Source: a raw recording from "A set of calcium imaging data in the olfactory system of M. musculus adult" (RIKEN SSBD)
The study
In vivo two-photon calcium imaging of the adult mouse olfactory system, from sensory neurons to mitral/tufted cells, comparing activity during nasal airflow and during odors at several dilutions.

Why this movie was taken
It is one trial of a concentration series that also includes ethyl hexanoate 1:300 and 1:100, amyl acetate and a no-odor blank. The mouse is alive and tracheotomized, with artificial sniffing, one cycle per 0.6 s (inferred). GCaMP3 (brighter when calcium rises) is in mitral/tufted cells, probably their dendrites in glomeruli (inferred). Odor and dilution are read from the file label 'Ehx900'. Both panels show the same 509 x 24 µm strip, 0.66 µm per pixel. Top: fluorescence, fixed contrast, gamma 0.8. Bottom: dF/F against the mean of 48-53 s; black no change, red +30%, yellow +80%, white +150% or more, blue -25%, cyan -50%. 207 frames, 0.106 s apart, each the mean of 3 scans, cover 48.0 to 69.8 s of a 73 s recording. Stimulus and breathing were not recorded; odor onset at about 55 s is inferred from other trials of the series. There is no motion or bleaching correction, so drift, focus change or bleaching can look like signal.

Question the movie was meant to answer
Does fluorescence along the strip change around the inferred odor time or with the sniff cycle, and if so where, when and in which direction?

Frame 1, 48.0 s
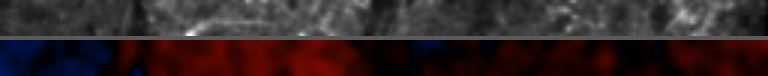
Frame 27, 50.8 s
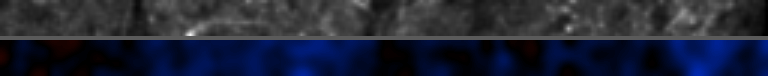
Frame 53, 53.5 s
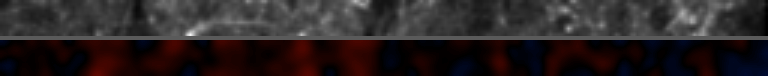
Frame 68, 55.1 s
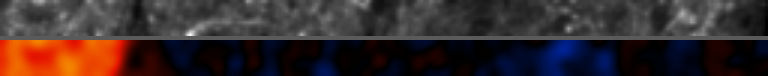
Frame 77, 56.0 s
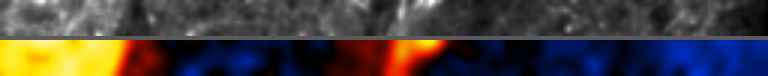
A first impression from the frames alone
Odor re-times sniff-locked mitral/tufted activity in opposite directions in neighbouring regions. Measured in the notes: before the inferred odor the end region peaks about 0.2 s after the far end and the patch about 0.07 s after it. During the odor the end-region lag shrinks to about 0.03 s, while the patch lag grows to 0.15-0.23 s. The patch has little mean response, so an average over sniffs would largely miss its change. Sniff-phase coding is known in mitral/tufted cells. Opposite shifts on either side of one dark gap suggest glomerulus-specific changes: faster receptor drive in one, early inhibition or later input in the other. That mechanism is inference. The far end is only a relative clock, and its own phase may shift.

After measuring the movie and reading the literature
Odor shifts sniff timing oppositely in two regions
In one mouse breathing through artificial sniffs, a weak odor made one olfactory-bulb region that it strongly excited peak earlier in every sniff while its neighbour, whose average brightness hardly changed, peaked later; this did not happen without odor, and at higher odor strengths only the neighbour's delay lasted.

The decisive tests of mechanism, a reference channel, recorded airflow and receptor-terminal imaging, cannot be run on these files, and there is one mouse and one trial per condition. What follows is about timing only.

Before odor each region of the strip brightens and dims with the artificial sniff at its own phase: relative to the far end, the end region lags 0.19-0.25 s and the patch 0.05-0.08 s in all five trials. Phase is flat inside a region and steps at its edge, as for glomeruli (inference).

With ethyl hexanoate 1:900 the end region, 161% brighter early in the odor, peaks earlier in 9 of 9 sniffs; the patch, changing only about 5% in mean, peaks later in 8 of 9. Lags go from 0.201 to about 0.035 s and from 0.072 to 0.181-0.234 s, as the first reader reported. The far end moves 6-10 ms, so it is not the cause. The blank shows nothing like it. Scan averaging at a fixed true phase gives at most 0.027 s, and leakage would have to be negative.

The pair is less general than the title suggests. It lasts through the odor in 1 of 3 ethyl hexanoate trials. At 1:300 it holds early, then the end region loses usable modulation; at 1:100 the end turns later in 7 of 9 sniffs. The patch delay holds in 3 of 3. Amyl acetate leaves the patch on the fixed clock (0 of 9 sniffs) and advances r4, which it excites strongly; but g3, also strongly excited by ethyl hexanoate, is delayed at 1:900. Part of both shifts remains seconds after the response ends.

Mechanism is inferred. Excitation-linked advance of mitral cells is known (PMC7378796). The patch change equals loss of a component timed with the end region's peak, which suits early suppression of the kind described in PMC12236928. Added late excitation fits as well, and PMC8059884 favours reduced input over lateral inhibition.

The record gives no paper. File name and topic suggest Iwata et al. 2017, whose title names mechanosensory-based phase coding of odor identity. I could not open it; as I recall, odor-evoked phase shift is its main claim, so I rate the core as already published. What might remain is the patch's slide over sniffs, seen in 2 of 3 odor trials with independent windows but not at 1:100. That is a lead, to be checked at 28 Hz in repeat trials and more mice.

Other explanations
1. Far-end phase shift: rejected at 1:900 (6-10 ms). It does matter elsewhere: amyl acetate (-45 ms) and 1:100 (to -120 ms); there the fixed clock was used. Under 1% for 1:900.
2. Light spilling from bright neighbours into the patch: rejected. Leak coefficients would have to be negative in both 1:900 windows and both 1:300 windows; removing 5-20% leak enlarges the delay. At 1:100, later window, coefficients are positive but impossible (above 1). About 2%.
3. Motion or focus: lateral sniff-rate motion is at most 0.05 displayed px; axial motion cannot be measured. About 2%.
4. Averaging, excerpting and display: averaging 3 scans at a fixed true phase, with random amplitude and decay, gave at most 0.027 s of shift in 300 simulations; a decay-time change from 0.3 to 1.0 s gives 0.020 s. Observed shifts are 0.11-0.18 s. Gamma does not matter. The excerpt ends before phases recover. About 1%.
5. Indicator saturation: cannot make the patch delay at 1:900; may cause the end region's collapse or reversal at 1:300 and 1:100 (untested).
6. Wrap-around: 'earlier' and 'later' are the shorter way round a 0.6 s cycle. The patch's gradual slide supports a true delay; the end changes within about 2 sniffs, so its direction is less secure.

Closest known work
Nearest paper opened: PMC7378796. Putative mitral cells fire earlier in the sniff during excitatory odors (268.6 to 206.7 ms), graded with rate; putative tufted cells do not, and show hyperpolarization after inhalation. Same: excitation-linked advance, early suppression. Left as different: a delay in a neighbouring region with little mean change, simultaneous with the advance, in imaging.
PMC12236928 (opened): earlier glomeruli suppress the cells of later ones from about 30-60 ms. Fits the patch; awake mice, not re-timing of a no-odor rhythm.
PMC8059884 (opened): M/T calcium suppression nearly always accompanied by reduced glutamate input; counts against lateral inhibition as the cause.
PMC6597857 (opened): diverse inhalation-linked latency and suppression under artificial inhalation, also with clean air; single inhalations at 0.25 Hz.
PMC10957668 (opened): review; mitral and tufted cells fire at different respiratory phases.
Iwata et al. 2017 (no PMC id found, NOT opened): probable source, likely already contains the core.

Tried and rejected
Rejected for 1:900: far-clock shift, sniff-rate drift, leakage, lateral motion, detector saturation, repeated frames, scan averaging, decay-time change. Dropped from my first version: overlapping-window drift p values, replaced by independent windows; the wider claim that the pair repeats at 1:100; and any rule that strong drive always advances. Not possible here: 28 Hz fitting, repeat trials, recorded airflow, reference channel, receptor-terminal imaging. A check failed on a syntax error. Ten searches did not reach the source paper; checks found no mention of it.

